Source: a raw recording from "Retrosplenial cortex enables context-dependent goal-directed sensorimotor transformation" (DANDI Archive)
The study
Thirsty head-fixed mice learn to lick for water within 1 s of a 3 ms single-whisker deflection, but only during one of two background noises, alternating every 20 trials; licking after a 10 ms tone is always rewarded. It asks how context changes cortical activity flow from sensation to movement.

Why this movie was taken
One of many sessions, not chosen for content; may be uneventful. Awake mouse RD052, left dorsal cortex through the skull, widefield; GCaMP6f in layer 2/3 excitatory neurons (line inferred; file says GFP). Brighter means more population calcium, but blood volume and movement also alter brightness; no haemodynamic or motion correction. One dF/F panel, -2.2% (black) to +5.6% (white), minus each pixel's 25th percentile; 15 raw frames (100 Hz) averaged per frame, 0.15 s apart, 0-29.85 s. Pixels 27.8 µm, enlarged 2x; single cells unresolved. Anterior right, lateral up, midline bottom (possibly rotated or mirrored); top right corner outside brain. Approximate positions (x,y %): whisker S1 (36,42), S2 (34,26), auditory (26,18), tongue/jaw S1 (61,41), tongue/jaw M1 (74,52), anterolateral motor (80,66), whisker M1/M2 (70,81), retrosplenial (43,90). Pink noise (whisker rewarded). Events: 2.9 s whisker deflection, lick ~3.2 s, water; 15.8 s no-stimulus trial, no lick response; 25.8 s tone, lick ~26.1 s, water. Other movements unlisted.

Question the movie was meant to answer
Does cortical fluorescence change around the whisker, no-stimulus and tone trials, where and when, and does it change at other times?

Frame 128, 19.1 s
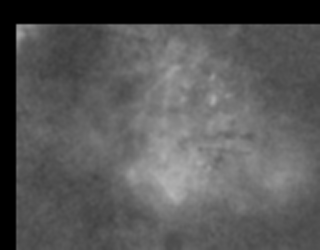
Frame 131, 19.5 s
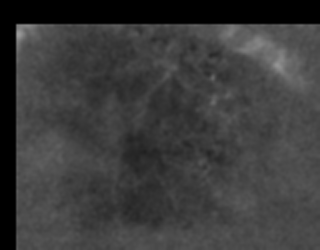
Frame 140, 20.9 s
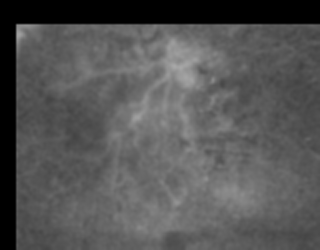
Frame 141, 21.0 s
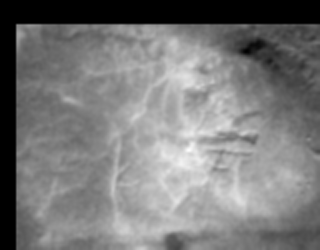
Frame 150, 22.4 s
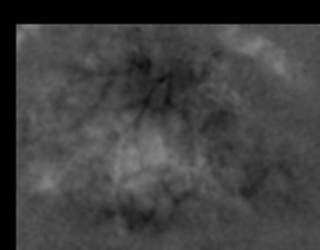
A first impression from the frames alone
A branching vessel tree turns bright before an unlisted movement-like state, then dark, and the deepest trough of the recording follows. Seen: the lateral branches are faintly bright at 19.5 s and clear at 20.4 and 20.9 s, when the anterolateral edge has not yet turned black. They stay bright at 21.0-21.3 s, are dark at 22.4 s, and by 22.9 s most of somatosensory and lateral cortex is at the display floor. The brightening therefore starts before the displacement that marks the movement-like state. Known: haemoglobin absorbs the excitation and emission light, so less blood brightens a vessel and more blood darkens it. Inference: the arterial tree may constrict and then dilate strongly, as an arousal change or a slow vasomotor swing could produce. The trough is much wider than the limb burst at 21.9 s, so local neurovascular coupling alone may not explain it. Only one such sequence is clear, the tree may include veins, and scattered light or slow displacement could also brighten it.

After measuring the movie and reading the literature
Cortical vessels darken after larger movement bouts
A tree of surface blood vessels over the mouse cortex turned dark 1.6 to 2.6 s after all 14 larger movement bouts examined in five clips, five of them in a mouse with a calcium-insensitive marker, so the bright-then-dark sequence is best explained by ordinary vessel widening and not by a special signal that predicts a deep trough.

Surface arteries over mouse somatosensory cortex widen when the animal moves. Haemoglobin absorbs the 488 nm excitation and green emission, so in uncorrected widefield fluorescence a vessel with more blood looks dark (established knowledge). Is one sequence, a vessel tree bright before a movement-like state, then dark, then the deepest trough, something more? Vessel width, raw-frame registration and reflectance could not be tested on this excerpt, so dilation is inferred.

The sequence is real. The tree is bright at 20.4-20.9 s while the edge is in its resting position, and dark by 22.4 s. With a mask drawn from other bouts, z is 10.5 before and -11.0 after. Ridges invert in place, and movement patterns explain 13% of the bright-tree image against 62% of displaced frames.

It is not unique. The tree is dark after 14 of 14 larger bouts in five movies, 1.55-2.60 s after onset. I chose those bouts as large; five smaller limb bursts in this movie gave no dark tree. The bright phase is weaker: before 11 of 14 bouts with the clip's zero, 10 with a median zero and 8 with a 75th-percentile zero. Subtracting a low percentile makes any vessel that sometimes goes very dark look bright at rest, so processing inflates this half, and constriction below a true resting level is not shown.

Nor is it clearly a prelude. At 20.1-20.7 s the tree barely exceeds the rest at 17-18.6 s (z 2.1), though it does exceed earlier rest (z 3.2-3.9); the larger rise comes with displacement at 20.85-21.3 s. It also brightened before the experimenter-timed whisker stimulus. Recovery from the last dilation is the simpler reading (inference). Tree brightness does not predict trough depth (rho -0.05, 20 minima).

The strongest comparison is the calcium-insensitive control, two movies of one mouse: dark after 5 of 5 bouts, bright before 4 of 5 with a median zero, with the tree leading cortex by 0.3-0.6 s and troughs to -2.3%. No calcium change is needed. In this mouse's other session the tree goes dark with little bright phase.

Here the deepest trough follows the widest of four bouts (72% of the field against 23-43%), but activity size did not predict trough depth across movies, and with 42% of pixels at the floor its depth is unknown.

The source paper has no haemodynamic, vascular or blood term; its GFP controls are trial-averaged. GFP changes tied to vessel calibre and movement-driven pial dilation are published (PMC12119086; PMC7556878). I judge this known physiology, useful as a caution about single trials.

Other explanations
(A) Displacement or focus change as sole cause: about 4%. Five movement modes from other bouts explain 13% of the bright-tree and 14% of the dark-tree image but 62% of the 21.0-21.3 s image (positive control); the residual bright tree still anticorrelates with the dark tree (-0.40). It does contaminate 21.0-21.9 s, and slow displacement without raw frames is not fully excluded. (B) Calcium haze or scattered light as main cause: about 2%; the tree is bright at dim tissue (20.55 s) and bright tissue (21.3 s), dark at dim tissue (11.85 s), and occurs with GFP. (C) A specific pre-movement/arousal constriction that primes a deep trough: about 5%. For: small excess over earlier rest, z 3.2-3.9; P(dark within 4 s | bright) 0.73 against 0.57 at mid level in this movie, 0.57 against 0.47 in RD049. Against: excess over the latest rest only z 2.1; no excess probability in GFP (0.38/0.41, 0.55/0.59); no relation to trough depth; bright for 8.8 s without a trough in 16214179. The index also rose from 0.10 to 0.20 between 1.5 and 2.7 s, before the experimenter-timed whisker stimulus. (D) Processing: the 25th-percentile zero makes a vessel that is sometimes very dark look bright at rest. It inflates the bright phase (35-70% smaller with a median zero in most bouts) but does not create the dark phase. (E) Post-bout calcium suppression may deepen the GCaMP trough; not separable here. (F) Slow vasomotion: not separable in 30 s.

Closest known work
Nearest: PMC12119086 (opened), GFP in mouse cortex, two-photon and widefield. Same: calcium-independent fluorescence changes at locomotion onset across dorsal cortex; vessel area explains over 80% of GFP variance in examples; vessel-shaped brightening attributed to vasoconstriction at locomotion onset. Differs: V1/ACC averages, locomotion not licking, no lateral tree bright-then-dark sequence in the passages read. PMC7556878 (opened, passages): locomotion rapidly dilates pial arterioles, blocked by muscimol. Same: dark phase. Differs: two-photon diameter. PMC11931294 (opened, passages): locomotion first lowers HbT in draining and meningeal veins, then raises it in pial vessels; differs in vessel type and in that the decrease follows onset. PMC7481125 (abstract only): retrograde pial dilation. Left as new: only single-trial examples in this dataset.

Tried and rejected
Templates from frames 137-139 or 150-151 suggested a strong pre-movement ramp (0.45 to 1.0), partly circular; replaced by masks from other bouts. Bright image against the 150-151 dark image is only r=-0.27; against the 79-81 dark tree -0.54. A frame-difference movement detector flagged no bouts in this movie, 16214745 or 16214740; there, onsets were read from edge displacement or regional traces. An earlier draft said less blood than session average; dropped, because the sign depends on the zero chosen. A tree-leads-tissue lag in five of six movies (coarse lags) is kept only for the two GFP movies.

